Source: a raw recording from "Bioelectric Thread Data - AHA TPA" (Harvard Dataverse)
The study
Fibrin threads seeded with human iPSC-derived cardiomyocytes (WTC-GCaMP6f line) and 5% cardiac fibroblasts are meant to carry excitation between pieces of heart tissue. Threads made under different conditions are optically mapped; this one was in RPMI/B27 culture (inferred from file names).

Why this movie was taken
It is one of repeated trials on one thread, unpaced or paced at 0.5-2 Hz; here 2 Hz, site logged as "top right". Trigger: 16 pulses, first at 0.29 s, then every 0.500 s; a stimulus does not imply a response. Four panels show one field. Top: voltage-dye camera (di-4-ANEPPS), raw left, -dF/F (0-2%) right, dominated by motion and vibration and not a reliable voltage readout. Bottom: GCaMP6f, raw left, dF/F (0-20.3%) right, brighter = higher calcium. Channel identities are inferred. Change runs black-purple-orange-pale yellow against a running baseline (2 s top, 4 s bottom), lightly smoothed, damped in dim areas. 409 frames of 20 ms (averaged from 1 ms), 0-8.18 s, whole recording; 60 µm per camera pixel, enlarged 2x. Motion is uncorrected; edge flicker can be movement, glow beside tissue scattered light. Contraction blocker use is not recorded.

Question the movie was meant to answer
Does calcium in the thread change during 2 Hz pacing, where, and with what timing relative to the pulses?

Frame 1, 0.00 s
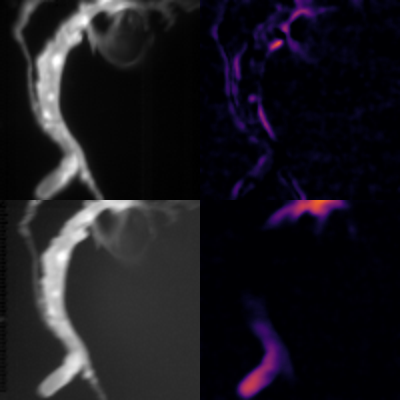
The living part of this preparation is a fibrin thread populated by human iPSC-derived cardiomyocytes and a small share of fibroblasts. It curves down from a bulkier attachment at the top to a fork, where a short, thick stub and a thinner strand diverge. In coupled cardiomyocytes generally, an action potential passes through gap junctions and opens L-type channels. The calcium that enters releases more from the sarcoplasmic reticulum, drives contraction, and is then pumped away. GCaMP6f reports that calcium rise, smoothed by its own kinetics. The 2 Hz pulses test whether each stimulus evokes a transient, and whether it travels the length of the thread.

The thread is already active before the first logged pulse, still 0.29 s away. Calcium is above the running baseline at the upper attachment, and in the lower thread down to the tip of the stub, where it is strongest on that side. The long middle stretch shows no rise, so the two ends are probably either separate active regions or at different phases of a beat. Spontaneous firing could explain this, as could a pulse given before recording began; one frame cannot show direction. Narrow voltage-camera streaks along tissue edges fit movement, not readable depolarization.

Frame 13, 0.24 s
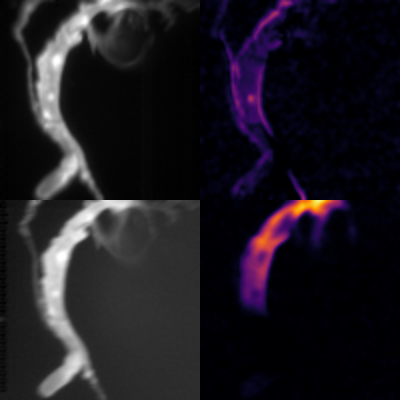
A wave of calcium release is travelling down the thread from its upper attachment. The rising front advances at a nearly constant pace along the curved segment to well below its midpoint, while cells already behind it keep brightening. This orderly spread fits cell-to-cell excitation, with each region probably triggering its own release through gap-junction coupling. The pace is roughly one to a few centimetres per second, slow for cardiac tissue, perhaps because coupling or excitability is weak.

Meanwhile the lower thread is recovering. Its GCaMP6f signal shrinks toward the stub and is nearly gone, as expected when calcium is pumped away after an earlier beat. The upstream end cleared first and the tip last, so the two ends noted earlier are more likely successive downward waves than separate active regions.

The new wave precedes the first logged pulse, so that pulse cannot have caused it. It enters from the logged stimulus side, so unlogged earlier pacing and spontaneous firing both remain possible.

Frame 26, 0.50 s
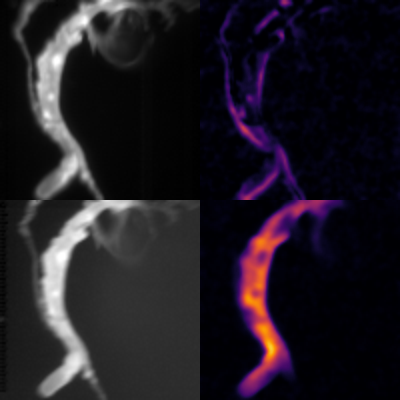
The calcium wave has now run the length of the thread and entered the stub, while the upper attachment recovers. Its front kept nearly the same pace, reached the fork about 0.4 s into the recording and filled the stub to its tip by 0.50 s. That is about 1.2 cm/s if 60 µm is one camera pixel, or roughly twice that if the logged 12 mm spans this field. Cells just above the fork then became the brightest as calcium release built up behind the front. This strengthens the reading of successive downward waves. The thinner strand shows only a faint rise at its origin, perhaps because it carries few cardiomyocytes, though dim areas are damped.

The attachment peaked near 0.26 s and has been fading since about 0.3 s, probably through SERCA and Na/Ca exchange. The logged pulse at 0.29 s therefore arrived at peak calcium and started no visible second front there: those cells may have been refractory, missed capture, or not yet responded.

Two small spots, one in the upper and one in the middle thread, stay low in dF/F but bright in raw GCaMP6f. At the middle spot the absolute calcium signal is about as large as beside it, so extra steady fluorescence, perhaps an autofluorescent clump, probably dilutes a normal response.

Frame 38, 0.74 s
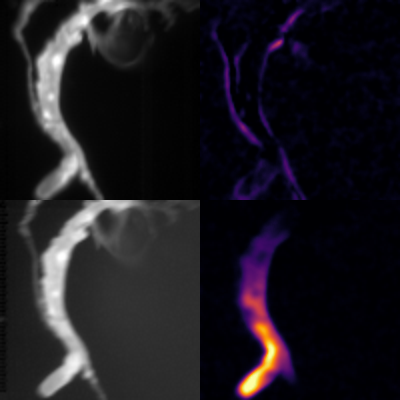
The thread is now relaxing from the top down while its far end reaches high calcium. The attachment has been back at baseline since about 0.70 s and the upper thread has lost most of its rise, probably as SERCA and Na/Ca exchange clear calcium. The fork levelled off near 0.65 s, but the stub tip has kept climbing until now, well after the front filled it at 0.50 s, and rivals the fork as the brightest region. Recovery thus follows activation order. The long climb probably combines slow release in immature cells with GCaMP6f kinetics. The stub's larger dF/F mostly reflects its lower resting fluorescence: its absolute rise is similar to that of the middle thread, so stronger release per cell need not be involved.

No second front has entered 0.45 s after the first logged pulse, so a delayed response now looks unlikely. That pulse came while attachment calcium was at its peak, making refractoriness plausible, though failed capture is not excluded. The next pulse, due at 0.79 s, finds an attachment whose calcium has already recovered, giving a better test.

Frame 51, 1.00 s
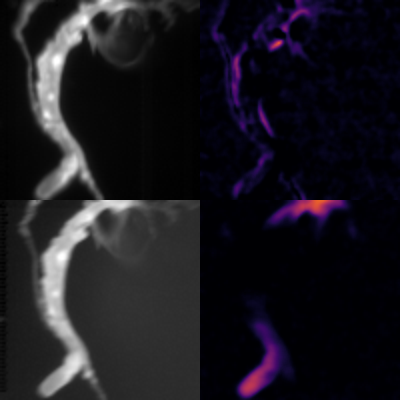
A new calcium wave has started at the upper attachment, and this time its timing fits a response to pacing. The attachment cells were quiet at 0.82 s and began to rise at about 0.86 s, some 70 ms after the 0.79 s pulse. They kept brightening while the front entered the top of the thread at about the pace of the previous wave. Faint signal also extends around the rounded tissue beside the attachment. The earliest visible rise is at the far end of the attachment, where tissue leaves the field toward the logged stimulus site, so the true origin probably lies beyond view.

Meanwhile the stub and fork have dimmed steadily, with the tip still the last to recover, so the old beat is ending as the new one begins. This pattern closely matches that at 0.00 s, implying a cycle of about 1 s, twice the pulse interval. Every-second-pulse (2:1) capture is therefore plausible, probably because recovery is too slow for 2 Hz, but spontaneous firing near 1 Hz would look the same. The 1.29 and 1.79 s pulses will help test this.

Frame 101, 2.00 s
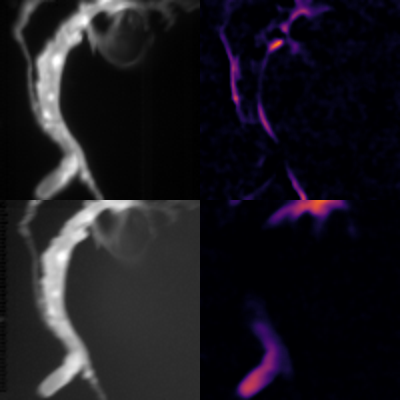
The thread has completed another full calcium cycle, and its timing strengthens the case for every-second-pulse (2:1) capture. The wave from the 0.79 s pulse ran down the thread at roughly 1-2 cm/s and filled the fork and stub by 1.50 s. Cells then recovered in the same top-to-bottom order, and the same small spots stayed low.

The 1.29 s pulse fell while attachment calcium was near its peak and launched no second front. By about 1.7 s those cells had returned to baseline, and from about 1.87 s, some 80 ms after the 1.79 s pulse, they were rising again. The pattern nearly repeats that at 1.00 s, so the cycle spans two pulses.

No partial wave died out within the thread, so failure probably occurs at or upstream of the attachment, perhaps through refractoriness. The matching phase at 0.00 s suggests pacing before the first logged pulse. Independent firing near 1 Hz is less likely, but two pulse-aligned beats cannot exclude it.

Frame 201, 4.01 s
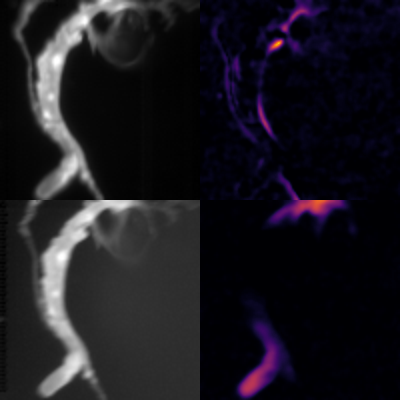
The thread has held a stable rhythm of one calcium wave for every two pulses. At 2.00, 3.01 and 4.01 s the tissue is in nearly the same state, about 0.21 s after a pulse, with calcium rising at the attachment while the lower thread and stub recover. In the latest cycle, the front again descended at about 1-2 cm/s, followed by top-to-bottom recovery.

The 3.29 s pulse fell near peak attachment calcium and launched no new front. The attachment was at baseline by 3.77 s and rising by 3.89 s, after the 3.79 s pulse. Such steady phase makes independent firing unlikely and 2:1 capture the best reading; unpaced recordings of this same thread show only one beat in about 8 s, starting mid-thread. Each local transient lasts about 0.8 s, so action potentials are probably also too long to follow 2 Hz.

No obvious weakening or alternation appears between matched beats. A faint diffuse voltage-camera signal descends with the wave, slightly ahead of calcium, as depolarization would, but motion could contribute.

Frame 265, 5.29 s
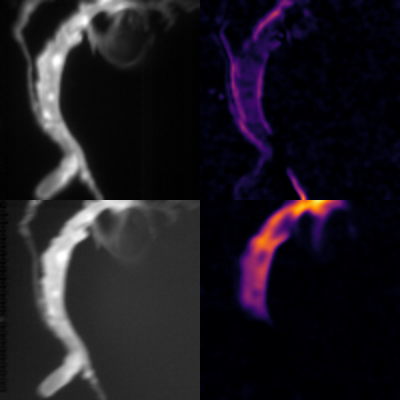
The thread has completed another beat on the two-pulse rhythm and is now well into the next. After the 3.79 s pulse, calcium release swept from the attachment into the stub, then cleared in the same order. The 4.29 s pulse again launched no second wave. A faint attachment rise at 4.87 s, about 80 ms after the 4.79 s pulse, grew into the current wave, now past mid-thread at about 1-2 cm/s while the stub rests at baseline.

The 5.29 s pulse therefore meets an attachment near peak calcium, which probably coincides with refractory membrane. Matched beats look alike, and the same small spots remain low.

The diffuse voltage-camera signal again descends, and by 4.65 s it had left the upper thread while calcium there was still raised. GCaMP6f bleed-through is an unlikely cause, since rising calcium would darken this inverted (-dF/F) display. A rise just before calcium and an earlier end fit an action potential, but motion remains a rival.

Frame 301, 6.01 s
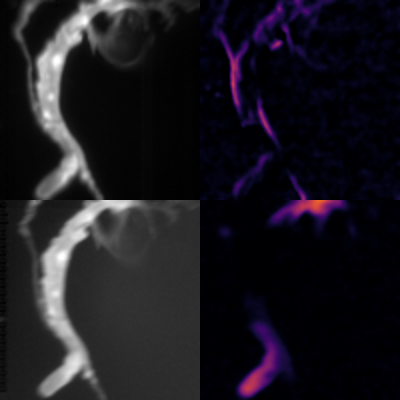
The thread has carried the wave from the 4.79 s pulse to its far end, relaxed behind it, and begun another beat. The front filled the stub by 5.53 s, when calcium was raised along almost the whole visible thread. The attachment then cleared while the stub climbed to its maximum around 5.75 s.

The 5.29 s pulse launched no second wave. By 5.77 s the attachment was back at baseline, and it rose by 5.89 s, within about 100 ms of the 5.79 s pulse, further supporting 2:1 capture. By 6.01 s a quiet upper thread separates the new wave from the fading stub, so the next front should meet cells that have pumped down their calcium.

The voltage-camera signal needs more caution in the stub. It flickers there even between beats, so faint signal near 5.3 s, before calcium rose at about 5.45 s, cannot be taken as early depolarization. Averaged over matched beats, the stub's main voltage-camera rise comes only about 40 ms before calcium, a lead compatible with excitation-contraction coupling.

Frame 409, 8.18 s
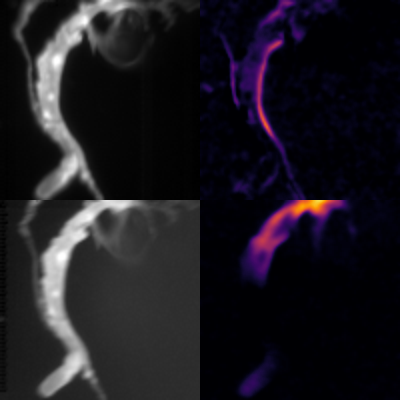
The thread has kept its 2:1 rhythm to the end: calcium at 7.18 and 8.18 s is nearly identical, two pulses apart. The wave already in the upper thread at 7.18 s, in phase with the 6.79 s pulse, descended at about 1-2 cm/s and filled the stub by 7.56 s. The stub peaked around 7.8 s as the attachment emptied. The 7.29 s pulse met high attachment calcium and started no second wave. After the last pulse, at 7.79 s, the attachment was rising by about 7.9 s, and that wave is now descending.

The stub rises soon after the ineffective pulse, but by continuity it is answering the earlier one, delayed by slow conduction. So every captured beat followed traverses the thread, and alternate pulses probably fail at or above the attachment, most likely through refractoriness. In a separate recording at 1.5 Hz, this thread answers every pulse, which supports a rate limit between 1.5 and 2 Hz rather than weak stimulation.

Recording ends before showing whether waves stop without pacing.

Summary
Cardiomyocytes in the fibrin thread conducted repeated waves of calcium release from the upper attachment to the stub. Each region probably triggered the next through gap junctions, then cleared calcium, in general by SERCA and Na/Ca exchange. One wave was already fading at 0.00 s while the next rose at the attachment, before the first logged pulse (0.29 s). That second wave filled the stub by 0.50 s. Later waves began at the attachment 70-90 ms after every second pulse (0.79, 1.79 s and onward), descended at about 1.2 cm/s (2.3 if the logged 12 mm spans this field), and reached the stub tip about 0.7 s after the pulse. Recovery also ran from the top down. The kymograph shows eight similar beats in the lower thread, 1.0 s apart, without alternation or marked decline. The beat matched to 7.79 s was still descending at 8.18 s. The steady rhythm fits one beat per two pulses, probably because the tissue recovers too slowly for 2 Hz.

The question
Largely answered. Calcium clearly changes along the thread and into the stub; the thin strand shows at most a faint rise. New waves follow alternate pulses, while the pulses between them find peak attachment calcium and start no wave. The 0.00 and 2.00 s frames show nearly the same phase, 0.50 s shows the filled stub, and 5.29 s shows an ineffective pulse. This movie alone cannot prove causation, because the rhythm preceded the logged pulses, but other recordings of the thread do much to settle it. Unpaced, it beat only once in about 8 s, from mid-thread and in both directions; at 1.5 Hz it answered every pulse; a second 2 Hz trial repeated this rhythm at the same phase. Earlier unlogged pacing best explains the wave present at the start.

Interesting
1. Conduction is slow (native human myocardium is about 80 cm/s [PMC10215511]), yet every wave followed reaches the stub. Weak gap-junction coupling, low sodium current or poor cell alignment could explain this. I am confident of the slowness, not its cause or exact value. A scale check, motion-corrected voltage mapping and connexin-43 staining would test it.

2. The fork and stub reach the largest dF/F, while two small raw-bright spots stay low. Resting fluorescence explains much of this: the stub is dim at rest with an absolute rise like the middle thread's, and the middle spot rises about normally over a brighter background. The upper spot is too bright on the display to judge. Staining for troponin and vimentin, plus a caffeine pulse to release stored calcium, would separate cell density from autofluorescence.

3. The rate limit lies between 1.5 and 2 Hz, and the site of failure seems to move. Here alternate pulses fail at or above the attachment; in a 1.75 Hz recording the attachment responds to each pulse, but some early beats are lost in the upper thread. I am confident of the pattern; refractoriness as its cause is likely but not shown. A faint voltage-camera signal precedes calcium by about 40 ms along most of the thread, so repeating with blebbistatin could show whether action potentials outlast the pulse interval.

